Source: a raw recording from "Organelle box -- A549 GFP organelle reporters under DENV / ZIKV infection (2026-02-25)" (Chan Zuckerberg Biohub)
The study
Live A549 human lung adenocarcinoma cells, each well carrying one GFP-tagged organelle marker, were imaged in 3D every 6 h on a spinning-disk confocal under four conditions: two uninfected replicate wells, Dengue virus and Zika virus.

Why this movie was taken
It is an uninfected control field (well A3) for the NCLN marker, one of 34 fields with this marker (17 uninfected, 9 Dengue, 8 Zika), collected to compare organelles with and without infection. It was not chosen for any event and may be uneventful. Left: GFP-NCLN (endoplasmic reticulum marker), a maximum projection that may not span the whole cell depth, reduced in size, gamma 0.7; the brightest parts can saturate. Right: label-free phase, one plane, same field. There is no nuclear, membrane or infection channel. 0.352 µm per pixel. Only 4 frames, at 0, 6, 12 and 18 h after the first frame; cells can move, divide or detach unseen between them. Contrast is fixed; bleaching, drift and focus are not corrected. Fields of one well may overlap and are not independent replicates.

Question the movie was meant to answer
In uninfected cells, do the NCLN signal, its distribution, and the cells' shape, number and arrangement change over 18 h, and if so how?

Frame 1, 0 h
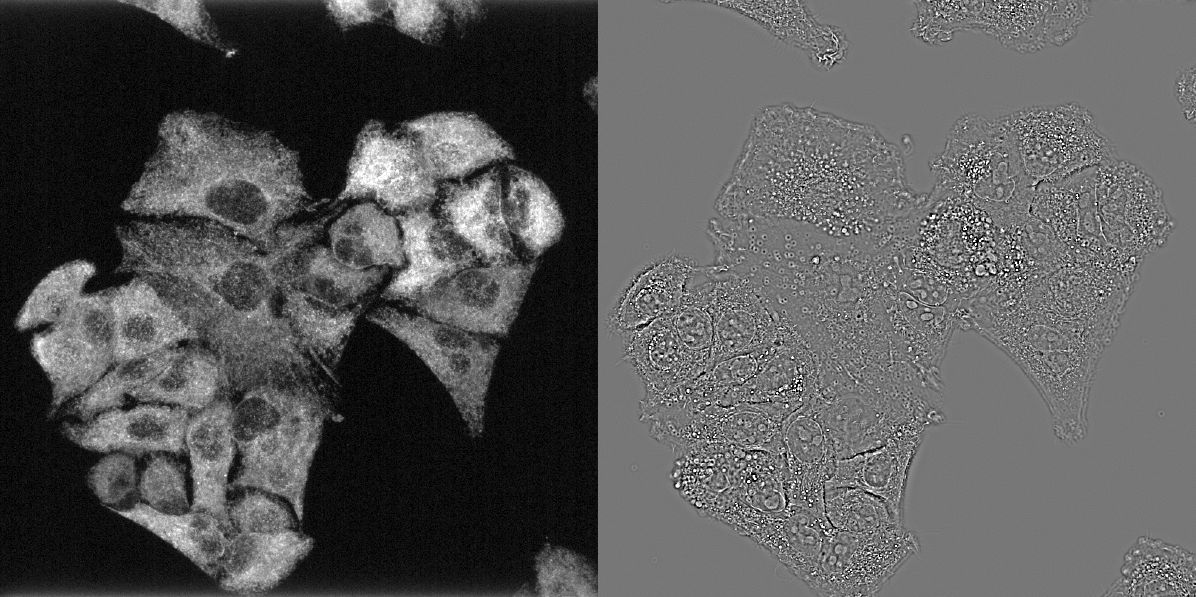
These A549 cells are epithelial tumour cells growing as a cohesive island, and their endoplasmic reticulum is reported by GFP-tagged nicalin (NCLN). From other work, nicalin is an ER membrane protein that partners with NOMO and TMEM147 at ribosome-bound translocons, where they help multi-spanning proteins insert into the membrane [PMC9630114]. Dengue and Zika make their polyprotein at the ER and reshape its membranes for replication, so this uninfected field shows how much the ER and cells vary on their own.

At 0 h the ER fills the cytoplasm of each cell as a fine, grainy mesh and leaves the nuclei as dark ovals, with no obvious large aggregates or collapse to one side. The main island holds about 28 nuclei, with open substrate around it for spreading. NCLN is roughly twice as bright in the compact cells of one lobe as in the broad, flat central cells. Expression may differ, but thicker cells also stack more ER into a projection. Phase shows abundant granules or vesicles, densest in a compact cell near the junction of the lobes, whose NCLN signal has several dark gaps: probably nuclear lobes or vacuoles. One tapered edge cell appears to have two nuclei. No cell is clearly in mitosis.

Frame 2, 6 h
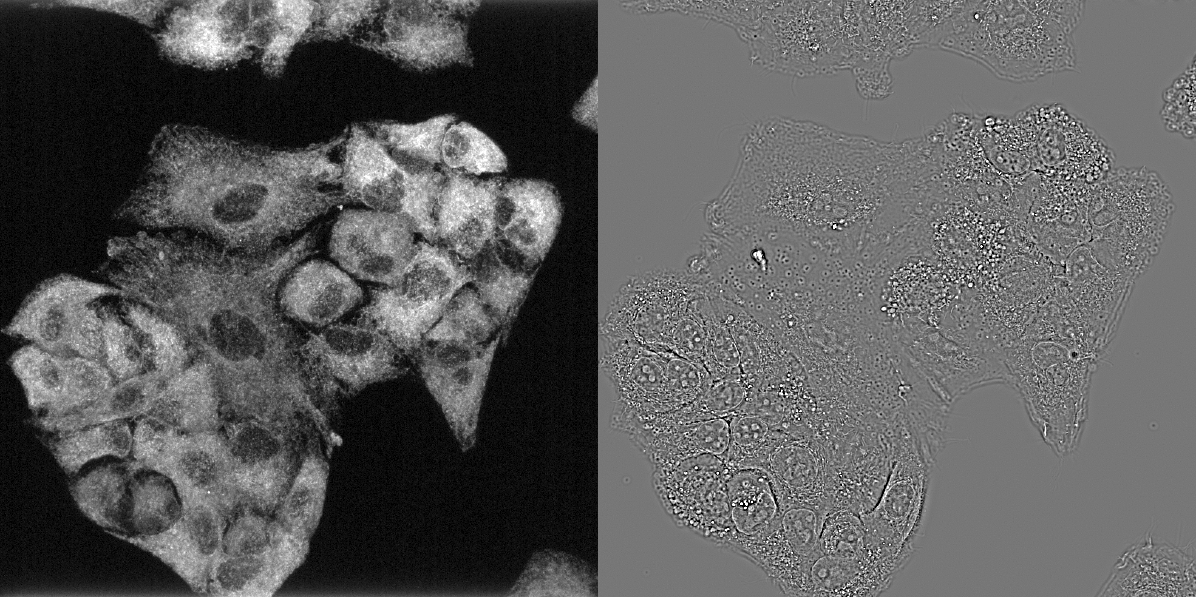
The island is consolidating while its cells migrate and change shape, and the ER reshapes with them. The large upper flat cell has extended a broad protrusion to the edge of the bright lobe, closing the notch, and fine NCLN-positive strands reach into it. On the opposite side a cell has spread into the notch beside the tapered cell, moving the border about 20 µm, and the neighbouring island has advanced by more than the small stage drift. Actin-driven spreading with microtubule-guided ER extension probably underlies this. The central flat cell's nucleus has moved about 13 µm, somewhat less than its own length.

Two compact, granule-rich cells now sit side by side at the lobe junction, where one stood out before. The upper still has more than one dark nuclear area. The lower occupies the place of a flatter neighbour seen at 0 h, so that neighbour has most likely contracted; neither is smaller than the original cell, which also argues mildly against division. In the tapered cell, phase outlines two unequal nuclei lying against each other and matching the two NCLN-dark ovals, so either it is binucleate or two cells overlap.

NCLN remains a fine mesh, still dimmest in flat cells. No mitotic figure is clear, but a division between frames could be missed.

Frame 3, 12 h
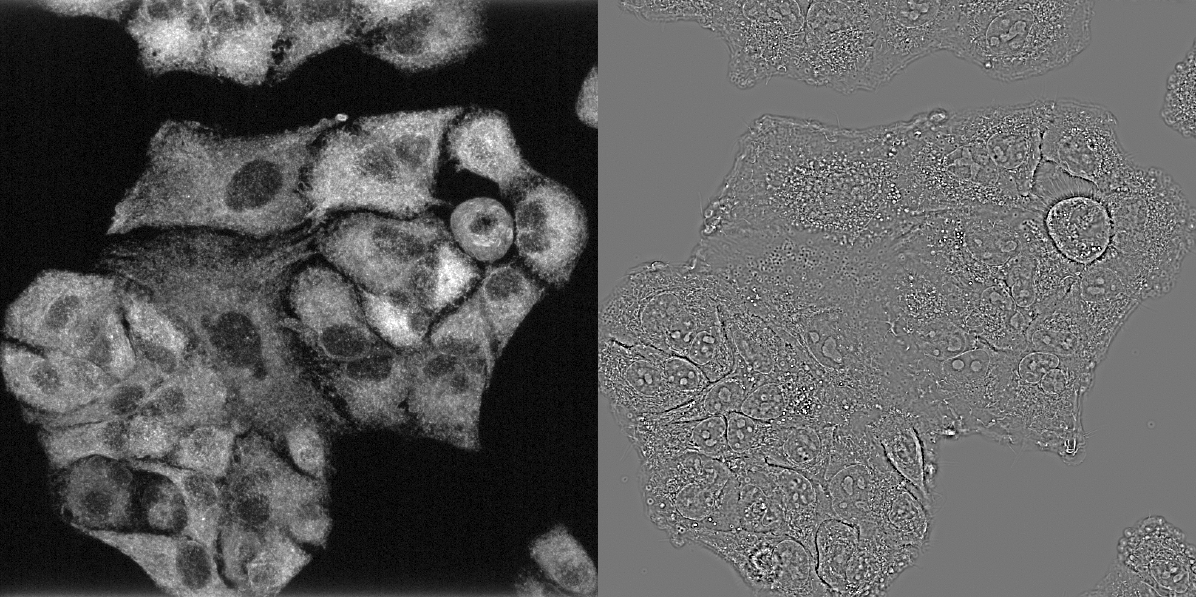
One cell in the bright lobe has rounded up and is probably in mitosis, the first good candidate in this field. It is a smooth sphere about 22 µm across with a refractile rim in phase, and its NCLN-marked ER lies in curved, concentric layers around an irregular dark centre. In other cells, the ER shifts toward sheets in mitosis [PMC5021524] and is excluded from the spindle zone at metaphase [PMC13337110]. The dark centre may be that chromosome and spindle zone, though without a DNA marker early detachment or death remains possible; there is no blebbing. Fine lines fan across the NCLN-free gap beside it in phase, probably retraction fibres still anchoring it.

Two small neighbours are now the brightest cells. They lie where one cell with a large nucleus lay at 6 h, with a phase-visible boundary between adjacent nuclei and ER massed on the outer sides, so they may be recent daughters; thickness probably adds to their brightness, and the division itself fell between frames. The tapered cell has broadened, and with its spreading neighbour has filled the notch between them; its two nuclei remain distinct in phase. The cells now in the place of the granule-rich pair are more elongated and less granular. If they are the same cells, their compact state was reversible, although focus affects granule contrast. Elsewhere the ER keeps its fine mesh, dimmest in the flat cells.

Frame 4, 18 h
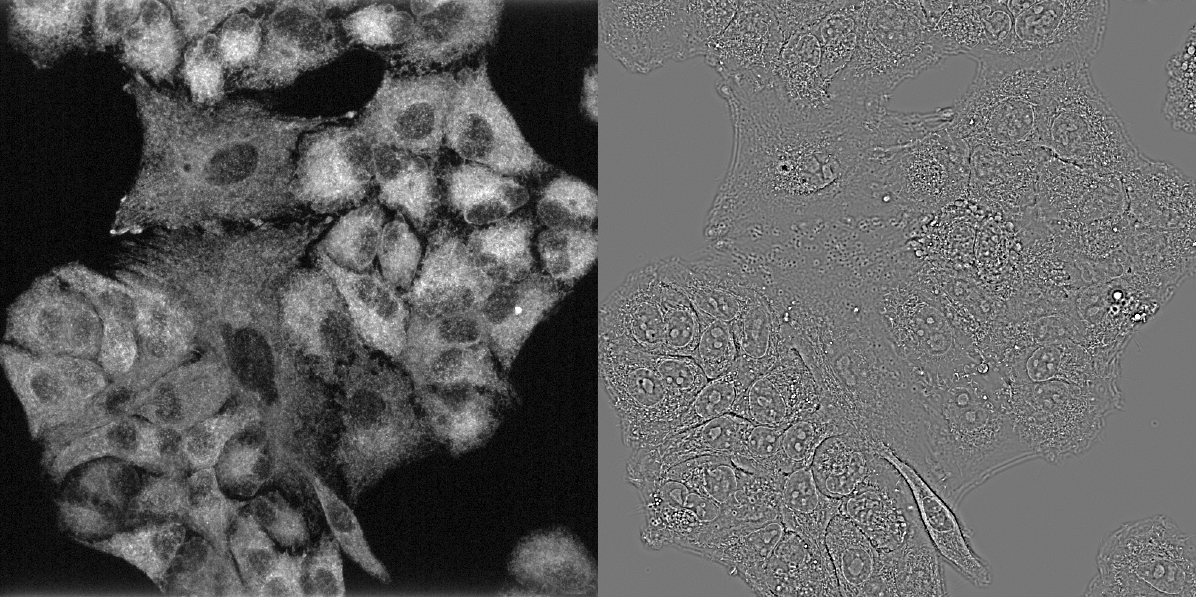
The rounded cell has probably completed mitosis and its progeny have respread. The sphere is gone, its NCLN-free gap is mostly filled, and the bright lobe holds several more compact cells. The main island now shows about 43 nuclei against about 28 at 0 h, a rise that division and inward migration could share; daughters cannot be assigned across six-hour gaps. This island and the upper one have both spread into the narrow gap between them and now meet, enclosing a cell-free hole. Refractile fragments with one small bright NCLN spot lie on the lobe's outer side, probably debris, so death of the rounded cell is not excluded.

Where the broadened cell lay, the two adjacent nuclei are still there, but an NCLN-poor seam now separates two ER-filled cell bodies. A boundary hidden earlier by overlap, or late separation of a binucleate cell, would explain this without a new mitosis. A compact, granule-rich pair is again at the lobe junction, but it sits where only the upper cell was; the lower cell's place is still held by a flat one. The pair may include daughters of the upper cell, so a return of the same two cells is not shown.

The central flat cell's nucleus has stretched further, to about 30 µm, and a spindle-shaped cell about 50 µm long extends from the lower lobe into open substrate, probably migrating.

NCLN stays a fine perinuclear-to-peripheral mesh, brightest in compact cells: over 18 h, shape and arrangement changed far more than ER organisation.

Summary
A549 cells hold together as an epithelial island while each one spreads, migrates and sometimes divides. Their ER, reported by NCLN at translocon-bearing membranes, remodels with cell shape. At 0 h a fine NCLN mesh filled the cytoplasm around dark nuclei, brighter in compact cells and dimmer in broad flat ones. By 6 h a flat cell had spread to the bright lobe, carrying NCLN-positive strands into its protrusion, and another cell had spread into the opposite notch. At 12 h one cell was a 22 µm sphere with concentric ER layers, probably in mitosis, two small bright neighbours looked like possible recent daughters, and the tapered edge cell had broadened.

By 18 h the sphere was gone and that lobe was more crowded. Division and respreading are likely, but unseen; nearby refractile debris keeps death possible. The two islands had spread together around a cell-free hole, and a spindle-shaped cell extended into open substrate. The six-hour gaps hide most divisions and the routes cells took.

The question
The movie answers the question partly. Shape and arrangement clearly changed: cells spread at 6 h, one rounded at 12 h, and the islands joined by 18 h. NCLN-positive cells covered about 50% of the field at 0 h and 74% at 18 h; three other uninfected fields also filled in (to 66–79%). Nuclei counted by eye in the main island rose from about 28 to about 43, but division cannot be separated from immigration without tracking or a nuclear marker. NCLN distribution stayed a fine mesh in all four frames, with no obvious aggregation or collapse; the rounded cell at 12 h was the main, transient exception. Mean NCLN within cells, with the display gamma undone, fell by about 8% over 18 h, and by 5–13% in the three other uninfected fields. Bleaching, cell spreading or lower expression could cause this, and projection, thickness and saturation limit comparison, so it should not be read as ER loss. One field cannot represent all uninfected cells.

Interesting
1. The two broad flat cells stay dim in NCLN in every frame and have very large nuclei: about 19–21 µm long in the upper cell, and from about 18 µm to nearly 30 µm in the central one as it stretched, against roughly 10–14 µm in many neighbours. They may be polyploid or senescent-like, with ER spread thinly; drug-treated A549 cells can become flat polyploid giants [PMC6199859]. The size difference is clear, its cause uncertain. DNA content, p21 or senescence staining, and NCLN integrated over full cell volume would test this.

2. Compact, granule-rich cells stand out at the lobe junction at 0, 6 and 18 h but less at 12 h. The 18 h pair is probably not the 6 h pair, because a flat cell still holds the lower position. The granules could be lamellar bodies, lipid droplets or endolysosomes. Confidence is moderate, because phase focus matters and identities are untracked. Frequent phase stacks with lipid and lysosome dyes would help.

3. NCLN-poor crescents border rounded cells in the lower lobe in all four frames, where phase shows closely packed cells. Thin ER-poor margins, overlap or one cell enclosing another could produce them; in entosis the inner cell lies in a wide vacuole [PMC7563411]. Confidence is low; a membrane marker and full-depth 3D imaging would distinguish these.

